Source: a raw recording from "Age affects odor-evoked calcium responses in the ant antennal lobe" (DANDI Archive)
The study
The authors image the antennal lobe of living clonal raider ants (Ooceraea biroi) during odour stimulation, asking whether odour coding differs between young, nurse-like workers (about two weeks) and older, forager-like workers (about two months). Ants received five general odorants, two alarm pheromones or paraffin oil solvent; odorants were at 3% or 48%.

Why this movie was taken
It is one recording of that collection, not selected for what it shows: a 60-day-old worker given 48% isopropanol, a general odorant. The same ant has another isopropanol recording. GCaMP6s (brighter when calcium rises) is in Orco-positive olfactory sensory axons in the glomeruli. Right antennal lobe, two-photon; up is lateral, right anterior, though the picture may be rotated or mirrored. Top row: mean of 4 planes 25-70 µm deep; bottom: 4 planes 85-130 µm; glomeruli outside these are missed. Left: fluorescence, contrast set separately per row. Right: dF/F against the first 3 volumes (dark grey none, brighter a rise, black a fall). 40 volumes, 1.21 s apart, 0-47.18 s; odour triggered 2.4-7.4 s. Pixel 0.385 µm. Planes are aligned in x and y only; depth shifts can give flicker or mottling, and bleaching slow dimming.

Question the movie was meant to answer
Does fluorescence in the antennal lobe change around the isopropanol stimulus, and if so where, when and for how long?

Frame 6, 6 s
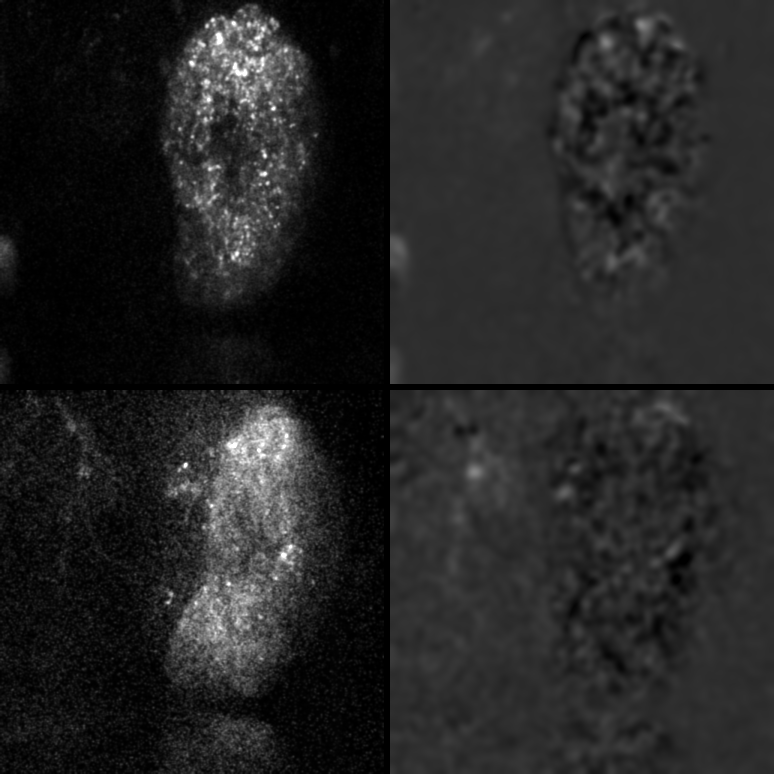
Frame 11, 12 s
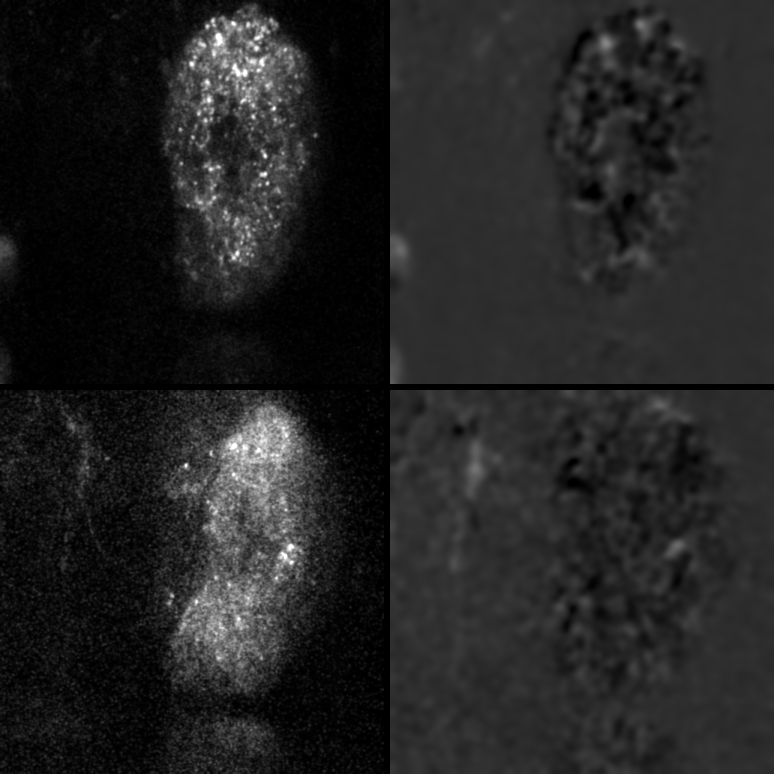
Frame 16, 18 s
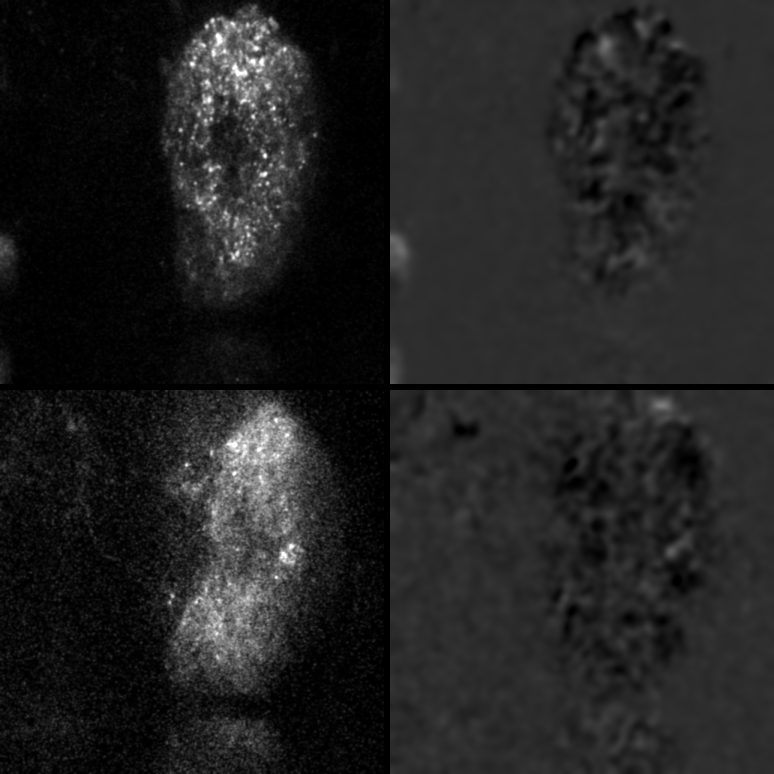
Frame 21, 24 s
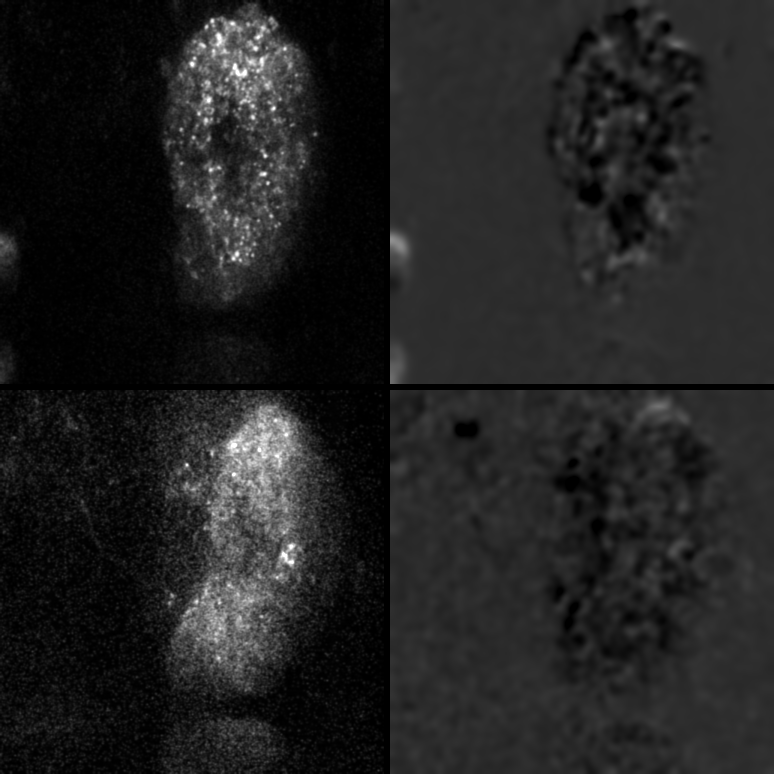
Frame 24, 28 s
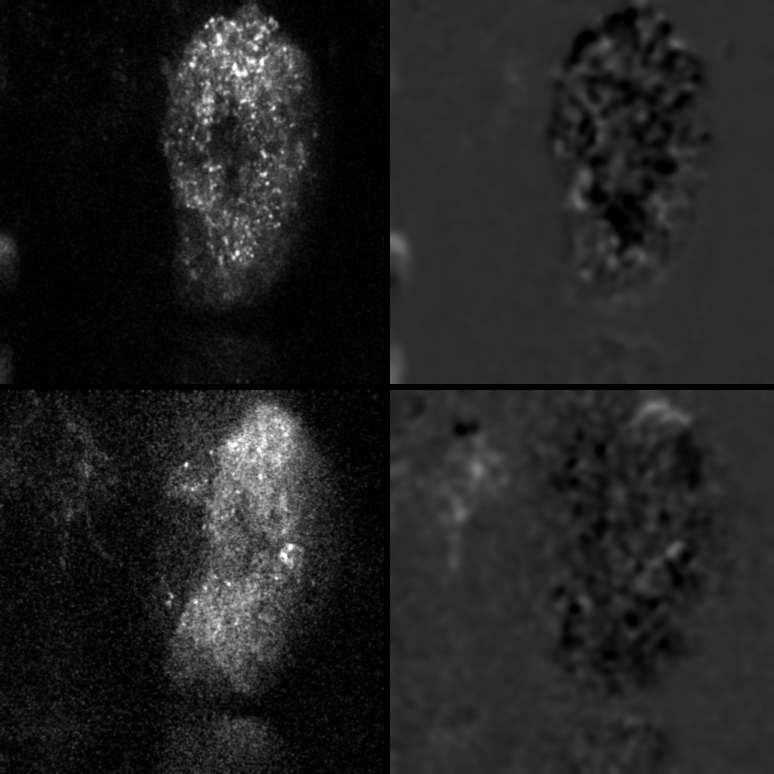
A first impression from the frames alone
Posterior neurites and the glow around them behave as two separable signals, mixed differently in the odour-period and later events. Seen: at 5 s a thin line rises first. At 6-7 s a swelling and a diffuse halo join it. By 8-12 s the halo has largely gone while the line and swelling stay bright and sharp, then fade by about 17 s. The 28-33 s event is different: the halo dominates from the start, a lower branch is bright, and the long sharp line is weak. If one structure were simply moving or firing, line and halo should keep the same ratio. Inference: two sources, for example one labelled neurite plus a mesh of fine unresolved neurites or out-of-focus tissue, recruited in different proportions. Alternatively, the line in the first event is a fibre brought into focus by the 5-6 s shift, and only the halo and swelling are calcium. The notes treat swelling, branch and halo as one response.

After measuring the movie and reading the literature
Two separable calcium signals behind the antennal lobe
Behind one ant's smell centre, labelled nerve fibres and the diffuse glow around them did not brighten in a fixed proportion in two of three recordings, so they are probably not one signal, but whether they belong to different nerve cells or to parts of one cell is untested.

Needed but impossible here: single-plane depth profiles, a calcium-independent channel, solvent trials and fibre tracing. One available test came out against the claim: in this movie, after removing the line and lobe-depth changes, the shallow patch no longer follows the deep halo (r 0.21; 12 of 33 circular shifts as high).

Behind the right antennal lobe of this 60-day-old clonal raider ant lie labelled processes: a trunk with a swelling, a lower branch and a separate curved fibre. Is the glow around them the same signal as the processes?

Seen: not in a fixed proportion. The halo/line ratio is 0.11 and 0.09 at frames 8-13 of the odour-period event and 0.33 in the event at 28-33 s, and this survives shifting the ROIs. Frames 6-7 (0.20) are less clearly different, especially without far-field subtraction (0.32 against 0.38). The lower branch is about twice as strong in the second event; the shallow fibre has a quarter of its first-event area while a shallow patch is equal in both. The line does not rise first, and the halo at 8-12 s is reduced, not gone.

Of two other recordings of this ant, one repeats the dissociation. With ethylpyrazine the ratio is 0.04, then 0.48, then 0.07 for similar line rises. In the isopropanol repeat intervals overlap. So the count is 2 of 3 recordings, 1 ant. Across planes, the shallow fibre follows the deep line in 3 of 3, and the shallow patch follows the halo in 2 of 3.

In 2 of 2 other older ants at 48% isopropanol a spot and glow rise in the odour period; the spot ROI was picked from those frames. A young ant at 3% ethylpyrazine has no clear spot, but its glow also rises slightly, 24 to 28. Age, odour and dose are confounded.

Depth movement is real. Focus alone cannot explain a line that decays while the lobe stays shifted, but averaging four planes could distort the ratio, and the ethylpyrazine halo drop is close to a static-fibre jump. A leaky one-source model fits this movie poorly but the others moderately (R2 0.64-0.85), so one neuron with unequal compartments stays open.

Untested: two cells, which neurons, and the driver; motion correlates only weakly with the halo. The source paper passages read treat glomeruli only. The nearest opened paper reports overlapping global and local activity in fly brain; new here is only that processes outside the glomeruli of this ant line are active in unequal mixtures.

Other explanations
1. Refocus of the line by the depth shift, only halo calcium (about 0.1 as sole cause). For: lobe pattern jumps at frame 6 (0.96 to 0.86 correlation with baseline) and static fibre and blob dim. Against: at frames 16-19 the lobe still matches its frames 7-10 state (0.93-0.95) but the line is back near baseline. Depth may still alter line amplitude; in the ethylpyrazine movie the halo drop at frame 26 is followed by a static-fibre jump at frame 27 (16 to 40), and depth components removed the main-movie patch-halo link.
2. One neuron with fast fine branches and slow thick trunk, or compartmental calcium (about 0.25). For: halo peaks before the shallow fibre in event 1; in the ethylpyrazine movie that fibre ramps after halo onset; in that movie and the repeat the leaky model reaches R2 0.64-0.85. Against: it fits the main movie poorly; nonlinear versions untested.
3. Blur of the line (about 0.05): two-photon excitation does not normally spread a thin line over tens of micrometres (established knowledge), and the ratio changes.
4. Field-wide glow or bleaching (about 0.05): far field subtracted; a second far ROI stays near zero in the main movie. But the far field moves between 12 and 23 in the ethylpyrazine movie and unsubtracted ratios are closer.
5. Movement or arousal as driver of the halo: untested, no behaviour recorded. Against: lobe-pattern motion correlates weakly with halo (0.19, 0.07, 0.05; with halo increases 0.26, 0.19, 0.41).

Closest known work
Nearest opened: PMC10495430 (opened). Same: overlapping widespread and local activity in an insect brain. Differs: Drosophila, cell-resolved, with behaviour. New here: only that labelled processes outside the glomeruli of an ant Orco line carry two signals in unequal proportions, in one ant. PMC11265976 (opened): same dataset and line, glomeruli only. PMC13733831 (abstract only): spontaneous OSN calcium events in clonal raider ant pupae, not adult fibres behind the lobe. PMC5063964 (not opened; search abstract): labellar Orco-driver neurons reach the mosquito subesophageal zone; anatomy only. PMC6664352 (not opened; search abstract): calcium signals differ between soma, axon and dendrite, supporting the one-cell rival.

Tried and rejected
Line-before-halo order: not supported (frame 5 ratio equals frames 6-7). Pure refocus: rejected as sole cause. Leaky single source, time constants to about 12 s: poor for the main movie, better elsewhere. Motion as halo driver: weak correlations. Main-movie patch-halo link: failed circular shifts both without (0.55, shift maximum 0.73) and with depth components. Fibre-line in the repeat failed before depth regression (0.54, shift maximum 0.70) and passed after it.
Could processing produce it? Averaging 4 planes 15 um apart can mix a line and a mesh from different depths and hide a line moving between sampled planes, so part of the ratio change may come from this; it does not readily explain a line that decays with the lobe unmoved. x-y alignment, display gamma and dF/F scaling are not the source: measurements used fluorescence with gamma undone, and residual xy shift was at most 0.2 px.

